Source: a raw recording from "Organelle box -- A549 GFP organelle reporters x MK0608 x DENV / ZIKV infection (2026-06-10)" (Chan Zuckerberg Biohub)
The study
Live A549 human lung adenocarcinoma cells carrying a GFP organelle marker and an mCherry virus reporter are filmed with or without dengue or Zika virus, in the antiviral MK-0608 or its solvent DMSO. The collection allows organelles to be compared across these conditions.

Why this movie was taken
It is an uninfected, DMSO (vehicle) control, one of 9 fields of this well; fields may overlap. Top left: GFP-TOMM20 (mitochondrial outer membrane), a maximum projection that may not span the whole cell depth. Top right: label-free phase, one plane. Bottom left: mCherry pAL40, a dengue infection sensor; from general knowledge, such sensors are anchored in the endoplasmic reticulum and move into the nucleus when cut by viral protease. Bottom right: merge, GFP green, mCherry magenta. Spinning-disk confocal, 0.352 µm per pixel. Only 4 frames, at 0, 6, 12 and 18 h after the first, so cells can move, divide or detach unseen. Fluorescence is reduced in size, gamma 0.7, fixed contrast; bright parts can saturate. Bleaching, drift and focus are uncorrected.

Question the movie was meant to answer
Without virus or drug, what do the mitochondria, the sensor's distribution and the cells look like over 18 h, and does anything change?

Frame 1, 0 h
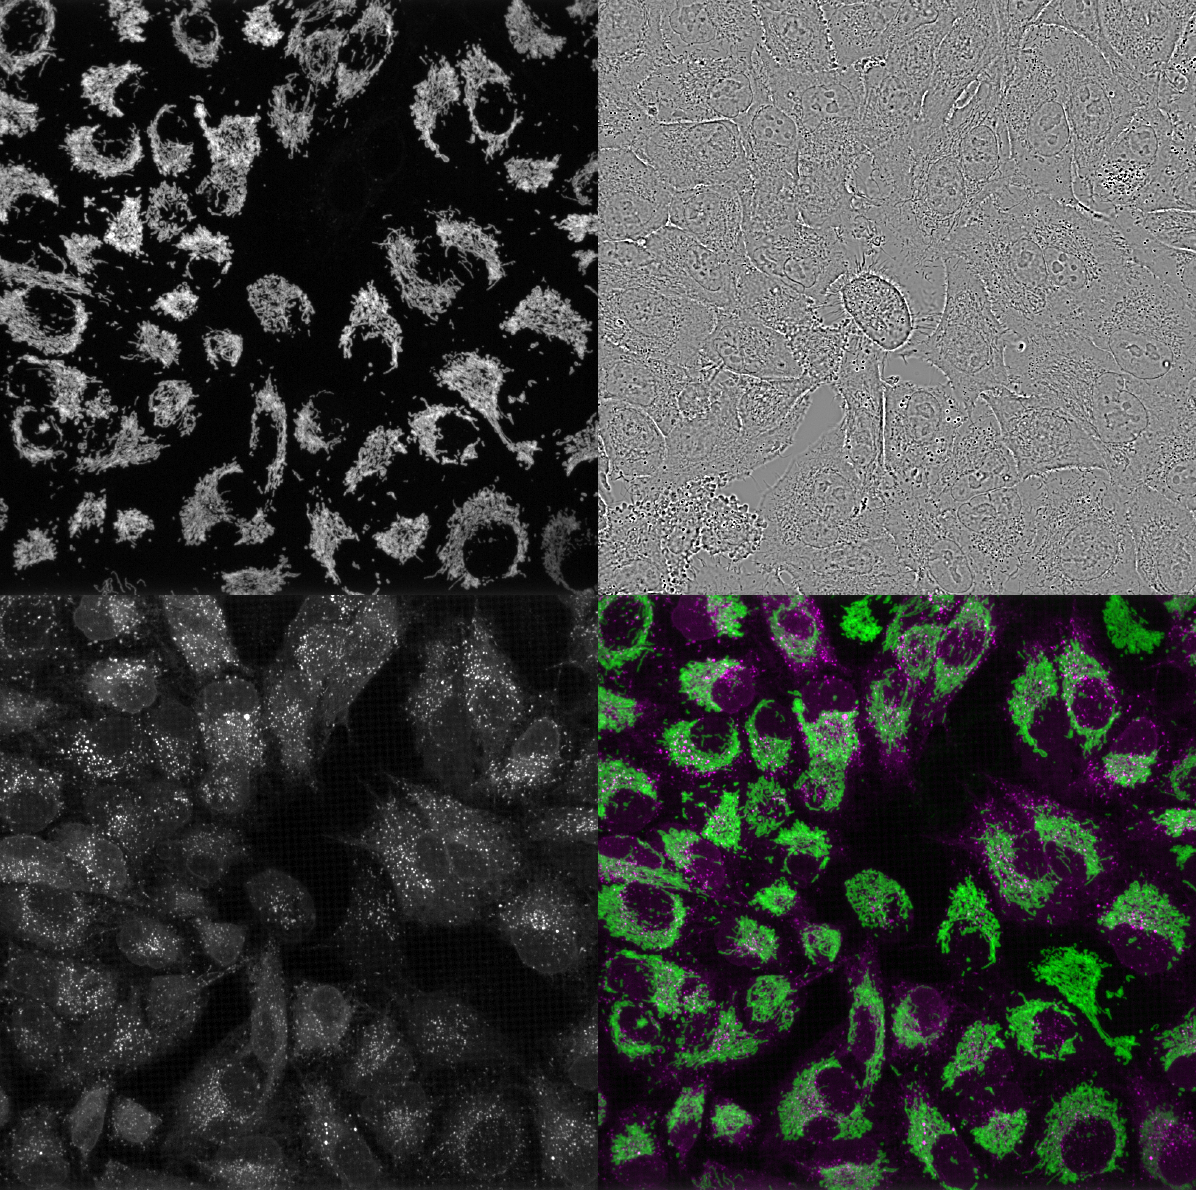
These A549 cells form a nearly confluent epithelial sheet, broken by a narrow wedge of bare ground, and with neither virus nor drug they set the baseline for judging infected wells. TOMM20, part of the import machinery on the mitochondrial outer membrane, outlines each cell's network. Mitochondria normally keep reshaping by fusion and fission while microtubule motors position them. Here most cells hold dense, largely filamentous networks packed beside or around a dark nucleus, with some short fragments at the edges, so there is no sign of wholesale fragmentation. Phase shows cells with nuclei where TOMM20 is nearly absent and the sensor is missing too, so reporter expression varies from cell to cell.

The pAL40 sensor should be held at the ER until dengue protease frees its mCherry to enter the nucleus, as in a similar published reporter [PMC9640912]. It appears as a weak haze with many puncta, often among the perinuclear mitochondria. The puncta are probably lysosomes, where mCherry fluorescence persists [PMC3931630], though aggregates are possible. Most nuclei are darker than the haze around them; a few match or exceed it, and without virus this must be background, perhaps from leaky anchoring or nonspecific cleavage.

Most cells are spread flat with visible nucleoli. One compact oval cell, fringed by fine fibres, still has its mitochondria networked to one side of a clear area that is probably the nucleus, so it may be retracting, spreading or only approaching division. Nearby, two small cells are ringed by refractile vesicles or blebs, a sign of surface stress or active blebbing, but both keep a compact mitochondrial network and the sensor, so they are not visibly dying.

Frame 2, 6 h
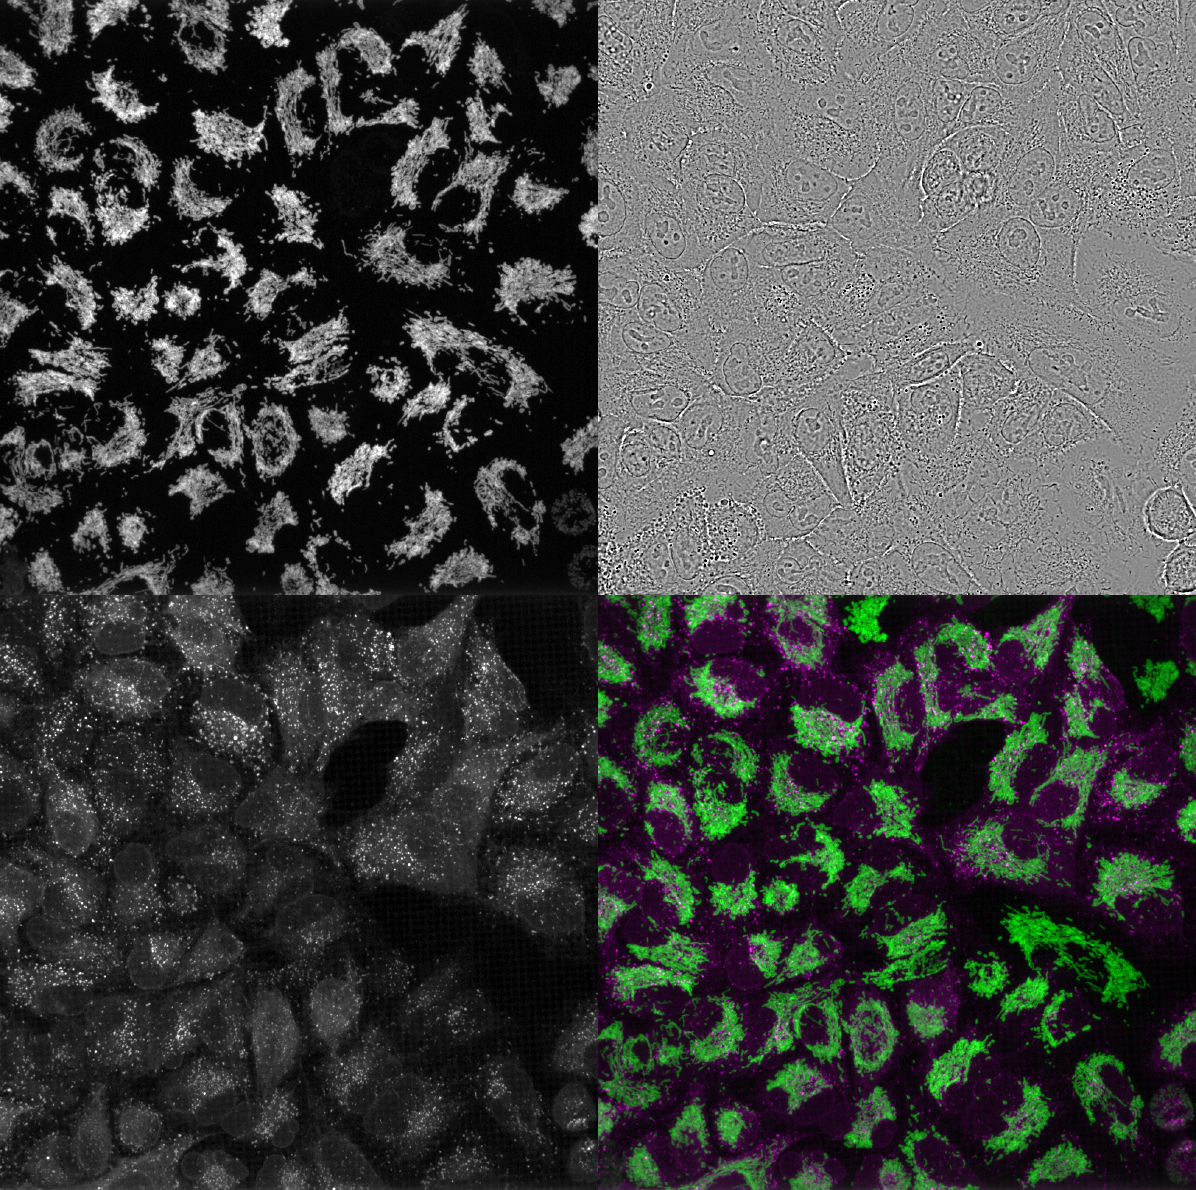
The sheet has rearranged without visible collapse: over six hours, A549 migration and spreading have closed the bare wedge below the former oval cell, while smooth, very thinly covered ground appears on the opposite side. That ground is fainter than cell bodies but not as blank as the earlier bare patch, so it is probably mostly thin lamella. The oval cell is no longer identifiable; it could have divided, spread or detached. Two compact round cells now sit side by side at the field edge, both with unusually dim TOMM20 arranged around a dark centre. A single flat cell with similarly dim TOMM20 lay there at 0 h, so they are probably its new daughters, although the division itself was not seen.

The neighbouring cells that lack both reporters, flat at 0 h, have drawn into a compact, raised cluster with extra rounded outlines, from division, contraction or piling up.

Mitochondria remain mostly filamentous. Several networks have stretched into parallel strands, probably as microtubule tracks realigned with cell shape. One cell with strong TOMM20 but little sensor appears to have extended its network into a long arc, showing that the two reporters vary independently.

pAL40 remains mainly cytoplasmic haze and puncta, with no general shift into nuclei, as expected without viral protease. The two vesicle-fringed cells persist with visible nuclei and intact mitochondrial networks, which argues for reversible surface stress or blebbing.

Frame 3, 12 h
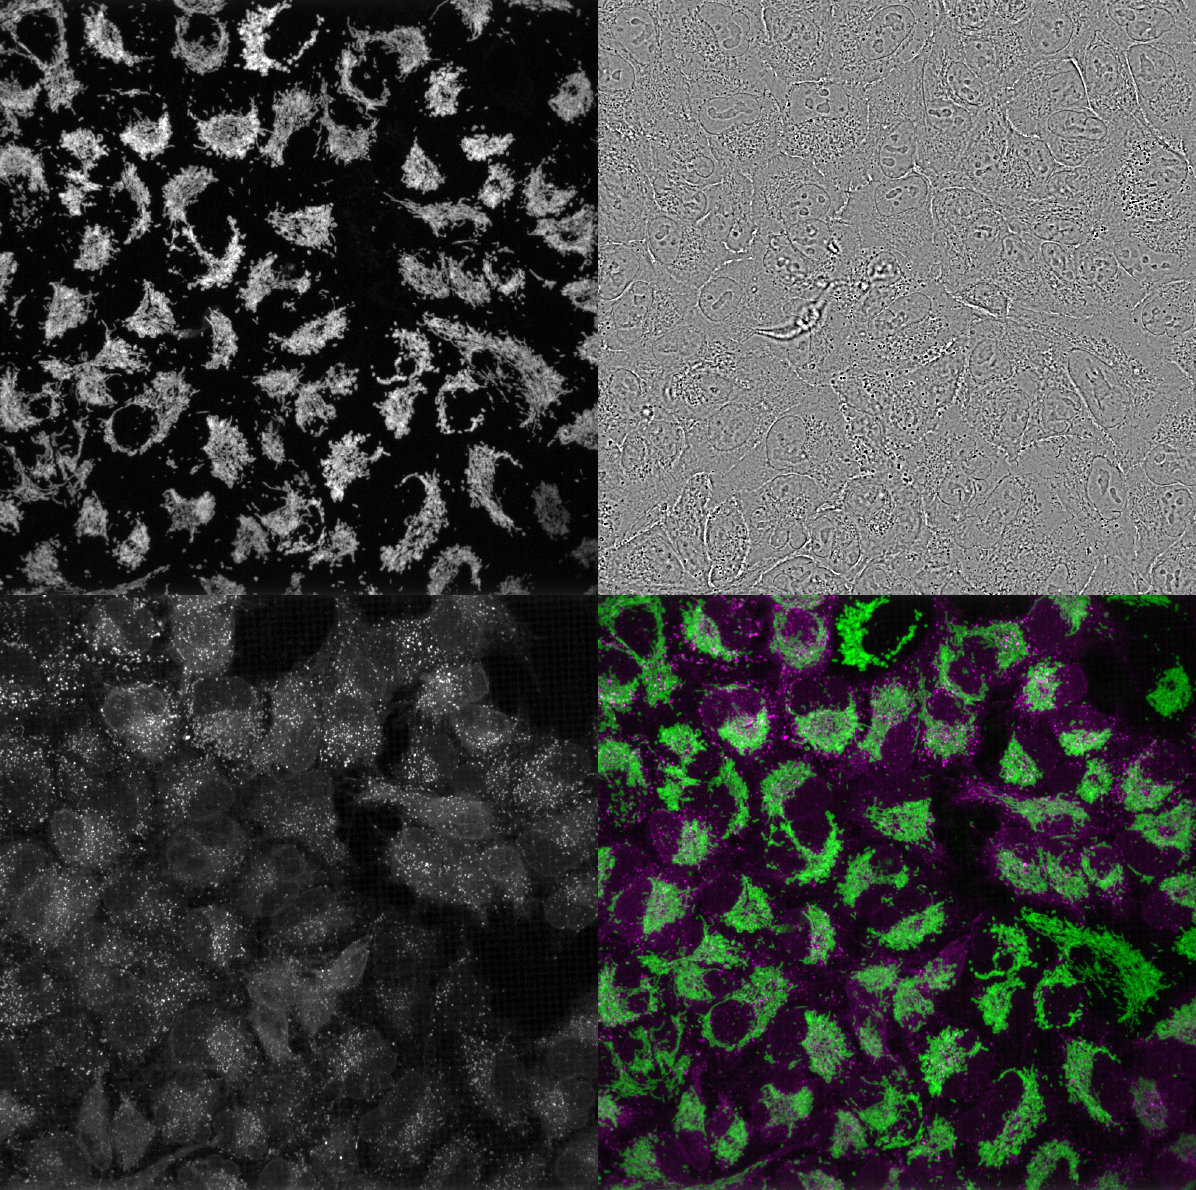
The sheet is closing up. Where ground was thin at 6 h, phase now shows cell bodies and nuclei and no smooth patches remain, consistent with continued spreading, migration and added cells. The two round cells at the edge are gone, and in their place lie two flat cells with the same unusually dim TOMM20. Their re-spreading as a matched pair strongly favours division over detachment, though six hours prevents certain tracking. The two vesicle-fringed cells have also smoothed their borders and kept their mitochondria, so that stress or blebbing was reversible.

Mitochondria have shifted modestly: many networks now end in short rods, beads and small rings, while the long-arc cell and a few others keep long filaments. Loose mitochondria have shortened a little, from a typical length-to-width ratio of about 2.3 at 0 h to 2.1 at 6 h and 2.0 now, so the drift was already under way by 6 h. Fission has perhaps gained slightly on fusion. Crowding, nutrient depletion or imaging light could contribute; focus is an unlikely cause because image sharpness is steady. Without virus, this is baseline drift.

A refractile, shrivelled body and a vesicle cluster now lie on the sheet with faint, blurred TOMM20, probably remnants of a dying cell above intact neighbours.

pAL40 remains haze and puncta without general nuclear accumulation. The brightest puncta are about a tenth dimmer than at 0 h but the haze is not. One guess is that puncta hold old, bleached protein while new synthesis renews the ER pool.

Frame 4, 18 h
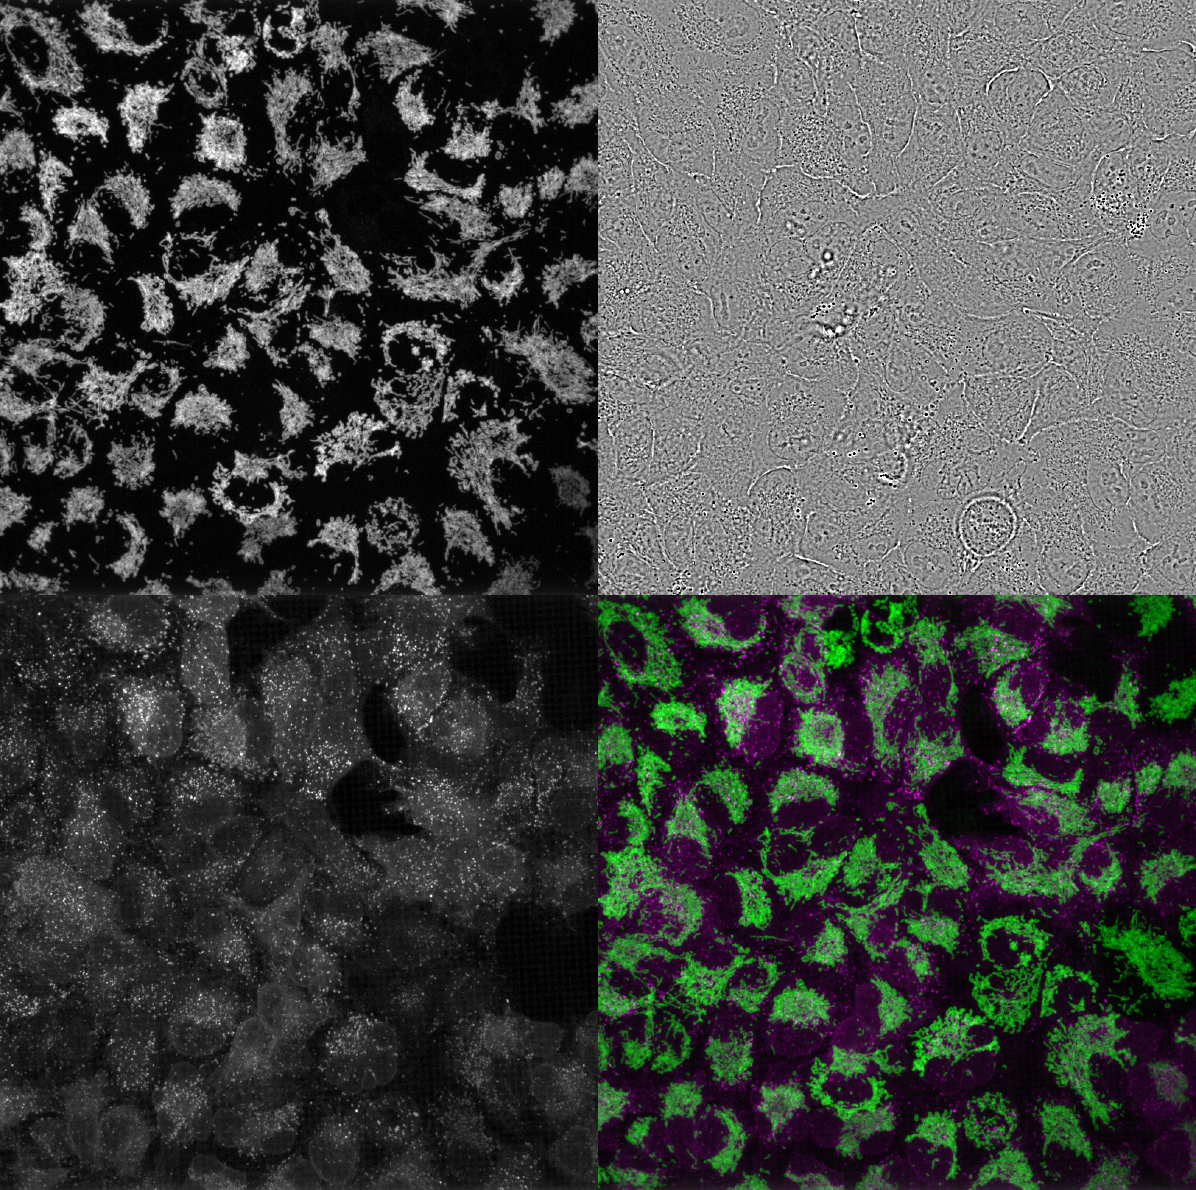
The uninfected sheet ends intact, more crowded and still turning over. The field now holds nearly 80 countable nuclei against about 60 at 0 h, and TOMM20 networks cover about a fifth more area, so cells have been added by division, by migration into the field, or both. One cell has rounded up near the lower edge, with a sharp refractile rim in phase and mitochondria scattered through its body instead of packed beside a nucleus. This fits early mitosis, when cells lose adhesion and disperse organelles before sharing them out, but without visible chromosomes, detachment remains possible. The two dim-TOMM20 cells remain flat nearby, as expected of surviving daughters. The shrivelled remnant has broken up or drifted off, leaving refractile beads and vesicles.

Mitochondria have not clearly fragmented further, but neither have they clearly recovered. Filaments and short pieces coexist, and loose mitochondria stay about as short as at 12 h, so the change since 0 h looks like a small lasting drift as the sheet fills. A few cells keep short, plump rods and small rings; because TOMM20 coats the outer membrane, hollow outlines could be swollen or looped mitochondria, suggesting mild local stress. The long-arc cell's network is probably now the broader, shorter patch nearby.

pAL40 remains haze and puncta, without general nuclear accumulation: a typical nucleus carries about 0.6 of the surrounding haze, as at 0 h. The brightest puncta are nearly a fifth dimmer than at the start, while the haze holds steady. The few nuclei that match their cytoplasm are background to allow for when scoring infection.

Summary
Uninfected A549 cells maintain an epithelial sheet by spreading, migrating, dividing and replacing lost cells. Their mitochondria are remodelled by fusion, fission and microtubule transport. At 0 h, TOMM20 outlined dense, mostly filamentous networks beside or around nuclei, while the pAL40 sensor showed weak haze and puncta. By 6 h, cells had closed one bare wedge, ground elsewhere was thinly covered, and several networks had stretched into parallel strands. Two round cells with dim TOMM20 sat where one flat, dim cell had been.

By 12 h, that pair had flattened again, so they were probably daughters. Cells covered the thin ground, two vesicle-fringed cells had smoothed their borders, and more networks ended in short rods and beads. A shrivelled body, probably a dying cell, lay on the sheet. By 18 h, it had been reduced to beads and vesicles or had drifted away. The field had gone from about 60 to nearly 80 countable nuclei. Filaments coexisted with short pieces, and a few cells had plump rods and rings. One rounded cell with dispersed mitochondria was possibly mitotic. The sensor never shifted generally into nuclei.

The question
The movie answers this partly. All four frames show a sheet that stays intact and grows denser, with mitochondria mainly filamentous and perinuclear. Loose mitochondria shorten slightly over the first 12 h and do not clearly recover; other uninfected fields of this well drift similarly, so this is baseline. The sensor remains haze and puncta. Typical nuclei carry about 0.6 of the surrounding haze at both 0 and 18 h, and a few match or exceed it, a virus-independent background. In contrast, in a dengue-infected field from another well the sensor fills most nuclei by 18 h. The brightest puncta dim by nearly a fifth while the haze does not. There is isolated probable death (12 and 18 h), one probable division (before 6 h) and one possible one (18 h).

Six-hour gaps prevent reliable tracking of fates or fusion and fission rates. One field without untreated cells cannot isolate DMSO effects.

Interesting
1. Reporter expression is uneven. One TOMM20-bright cell has little sensor at 6 and 12 h, with probable matches at 0 and 18 h; other cells visible in phase lack both signals. Silencing or clonal differences could explain this. The probable daughters share low TOMM20, so expression level may be inherited. I am confident of the variation, not its cause. Sorting and regrowing cells, then measuring transgene copies and mRNA, would test it. Sensor-poor cells could be wrongly scored as uninfected.

2. Sensor puncta persist, with about half overlying dense mitochondria throughout, and they dim without dispersing measurably. They may be lysosomes holding old, bleached mCherry while new synthesis maintains the ER haze, or aggregates. The dimming is clear; identity and cause are uncertain. LAMP1 or LysoTracker co-imaging, with reduced-light controls, would test this.

3. Plump rods and rings appear in a few cells at 12 and 18 h while neighbours stay filamentous. They could mean local stress or swelling, with moderate confidence in the shapes and low confidence in the cause. Membrane-potential and matrix dyes, faster z-stacks and reduced-light controls would separate swelling, looping, phototoxicity and focus.

